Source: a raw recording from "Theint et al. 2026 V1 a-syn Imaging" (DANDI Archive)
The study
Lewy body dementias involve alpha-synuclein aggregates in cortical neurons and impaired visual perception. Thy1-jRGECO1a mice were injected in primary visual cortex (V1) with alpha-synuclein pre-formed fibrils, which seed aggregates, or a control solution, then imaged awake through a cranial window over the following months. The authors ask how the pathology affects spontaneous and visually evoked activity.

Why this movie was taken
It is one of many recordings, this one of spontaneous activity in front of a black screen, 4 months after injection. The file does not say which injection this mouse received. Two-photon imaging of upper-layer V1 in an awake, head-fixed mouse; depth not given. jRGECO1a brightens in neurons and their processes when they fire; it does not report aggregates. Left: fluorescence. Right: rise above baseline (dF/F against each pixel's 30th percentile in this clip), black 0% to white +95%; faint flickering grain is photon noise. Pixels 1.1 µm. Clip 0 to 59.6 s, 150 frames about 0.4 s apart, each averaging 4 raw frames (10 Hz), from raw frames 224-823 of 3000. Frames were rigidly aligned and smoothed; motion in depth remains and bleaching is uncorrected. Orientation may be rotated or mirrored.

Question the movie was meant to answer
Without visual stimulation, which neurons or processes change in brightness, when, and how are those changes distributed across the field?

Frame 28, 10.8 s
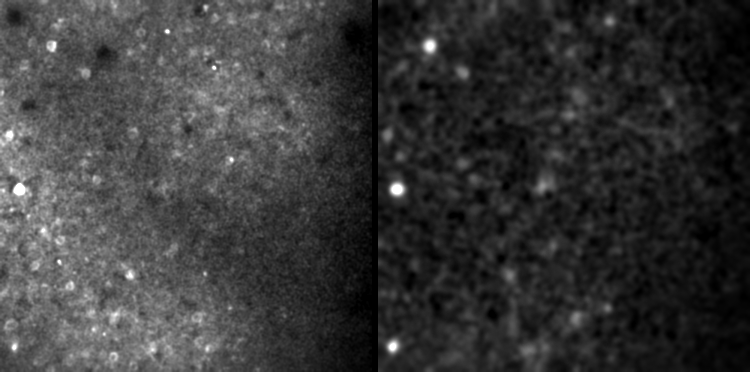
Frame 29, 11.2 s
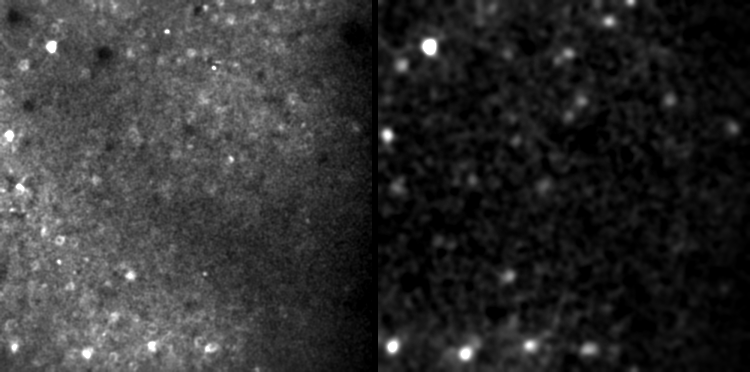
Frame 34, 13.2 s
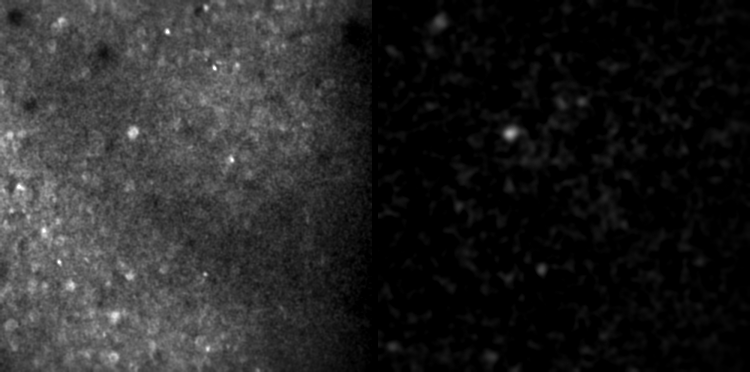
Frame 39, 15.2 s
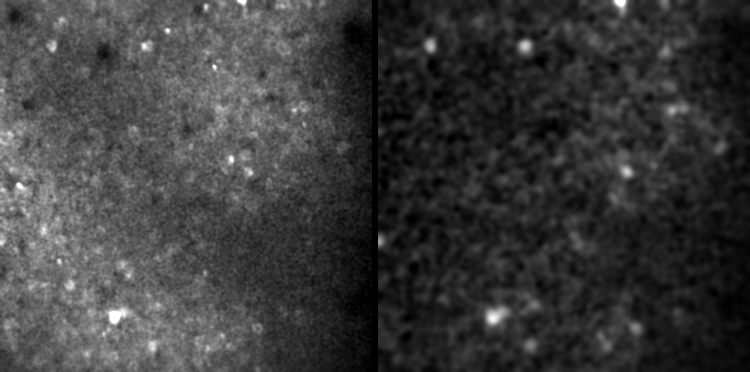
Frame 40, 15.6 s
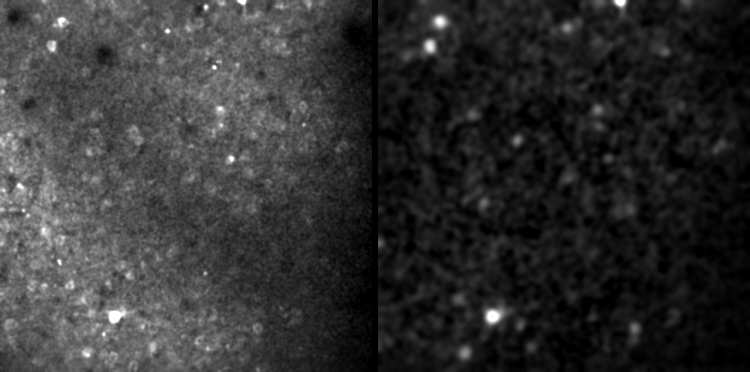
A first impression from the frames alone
The onset patterns at 10.8 s and 32.4 s look like the same multi-element pattern, with different followers. At both times the upper-left and corner neurons are strong, the same diffuse mid-field patch lights up, and faint cells near the lower edge are raised, over brighter neuropil. The patch also appears weakly with the pair at 29.6-30.4 s and perhaps 16.8 s, so it may be another member of the ensemble: an out-of-focus soma or a local dendritic or axonal tuft. What follows differs: a lower-edge row and a left-edge cell at 11.2 s, but top and right-side cells at 33.2 s. A shared starting ensemble feeding variable continuations would be interesting. Resting rings change at both onsets, so a recurring depth position could instead expose the same structures twice.

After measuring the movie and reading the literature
A small cell group brightens together repeatedly
In one minute of spontaneous activity in a mouse's visual cortex, four widely spaced cells and one blurred spot all brightened together at four moments, while most other active cells differed; such recurring groups are already well known, and a shared movement or arousal state is not excluded.

First, what could not be settled. The claim needs a reference z-stack, a behaviour record and the rest of the recording; none was available. My substitute, regressing out motion and brightness estimates, went partly against the ensemble reading: of four elements tested with the corner cell, only one lower cell stayed raised.

What is seen is clear. At 10.8 s and 32.4 s, upper-left and corner somata, a diffuse mid-field patch and two lower cells peak at almost identical positions. The frames are the fifth most similar of 10,440 separated pairs, eighth with listed positions masked. All five elements exceed threshold together in four frames, 28, 42, 75 and 82. Across seven corner-cell events, the upper-left cell and one lower cell join seven, the patch and other lower cell four. The reverse is looser: outside the named epochs the corner cell joins three of five upper-left events. Clip-wide, the largest overlap does not beat a strict surrogate (P=0.10), although total repeated pairs do (P=0.008).

Could motion or processing have made this? Each frame averages 0.4 s, so order within it is lost, and alignment leaves depth motion. Frames 28 and 82 share small changes in inactive structures (98.8th percentile) and a slight residual shift. Motion and brightness terms account for over 60% of the upper-left and corner variance, though these terms may themselves carry neural signal. Against motion as the main cause, the frames most like 82 by structure lack the pattern, gauge-matched and brightness-matched frames do not reproduce it, few structures dim together, and frame 42 has almost no shift. I put coactivity at about 70% and motion at 20%. Local wiring and shared arousal are not separable.

A starting group feeding different continuations is not established. Beyond one frame, follower overlap is at chance, which fits variable followers, but a left-edge cell precedes the first event and the ringed neuron the second. Two large events cannot show causation. The patch is about soma-sized and is probably an out-of-focus cell (inference).

The cells cannot be followed elsewhere. Unusually large frame overlaps occur in two of four other spontaneous movies, and excess repeated pairs in one. Recurring spontaneous ensembles in awake V1, with stable and flexible members, are already described (PMC8376248). The source paper could not be opened and this mouse's injection is unknown, so nothing here bears on synuclein.

Verdict: a real resemblance, most likely an ordinary coactive group.

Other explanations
1. Recurring depth or lateral displacement exposes the same structures. About 20% as the main cause. For: inactive structures are unusually alike in 28 and 82 (98.8th percentile), 28 and 68 (98.7), and 75 and 82 (96.6); pattern score correlates about 0.44 with that similarity. Frames 28, 68 and 82 share a small residual shift (about -0.2 px vertical, +0.2 px horizontal), and warp is at the 84th, 92nd and 95th percentiles there. Motion and brightness terms explain 61-63% of the upper-left and corner variance and 44% of the patch. Against: the frames most like 82 (37, 39, 77, 40, 147) score 0.9-8.2 against 33.4; gauge-matched frames do not show the rise; frame 42 has almost no shift; falls do not match rises. The decisive test, a reference z-stack, cannot be run.
2. Common drive by arousal, whisking or running: compatible with the best explanation and included in its 70%; untestable without behaviour.
3. Chance overlap: about 5%.
4. Neuropil flare lifting everything: under 5%; local background was subtracted and bright frames 39 and 141 lack the pattern.
5. A starting core feeding different continuations: about 3%. Other cells lead by a frame, and two large events cannot show feeding.

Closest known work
PMC8376248 (passages opened), Long-term stability of cortical ensembles, is nearest: awake mouse V1 layer 2/3, spontaneous activity before a static screen, coactive groups detected against circular-shift surrogates, with stable 'core' and flexible members. Same: recurring coactive group with variable participants. Differs: GCaMP6, multiplane, days to weeks; 'core' means cells kept across sessions, not leaders within an event. What is left as new: only this particular field's example; nothing of principle.
PMC8643497 (passages opened): striatal alpha-synuclein fibrils, awake S1; pairwise correlation raised during whisking, not at rest. Differs in region, indicator and measure.
PMC7318612 (passages opened): z-motion during awake V1 imaging alters apparent signals, mainly of small structures. It supports taking the depth rival seriously.

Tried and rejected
Whole-field static correlation as a depth gauge: 28-82 ranked 7,597 of 10,440, but it is dominated by the fixed image; replaced by 654 bright and dark features. That gauge is weak: first component 2.9% (null 1.5%); adjacent frames correlate 0.134, distant ones -0.011. Its similarity to map similarity across pairs is 0.54, so it may contain activity or share motion.
The first held-out map chose frames from the same traces, hence circular; replaced by corner-only triggering.
Circular-shift overlap surrogates break shared population bursts and so overstate specificity; replaced by rate- and count-preserving swaps, which weakened the result: clip-wide maximum P=0.10.
Not possible: matching cells in the second mouse-904 movie; a z-stack; behaviour; the other 2,400 raw frames. The grating movie was not opened.

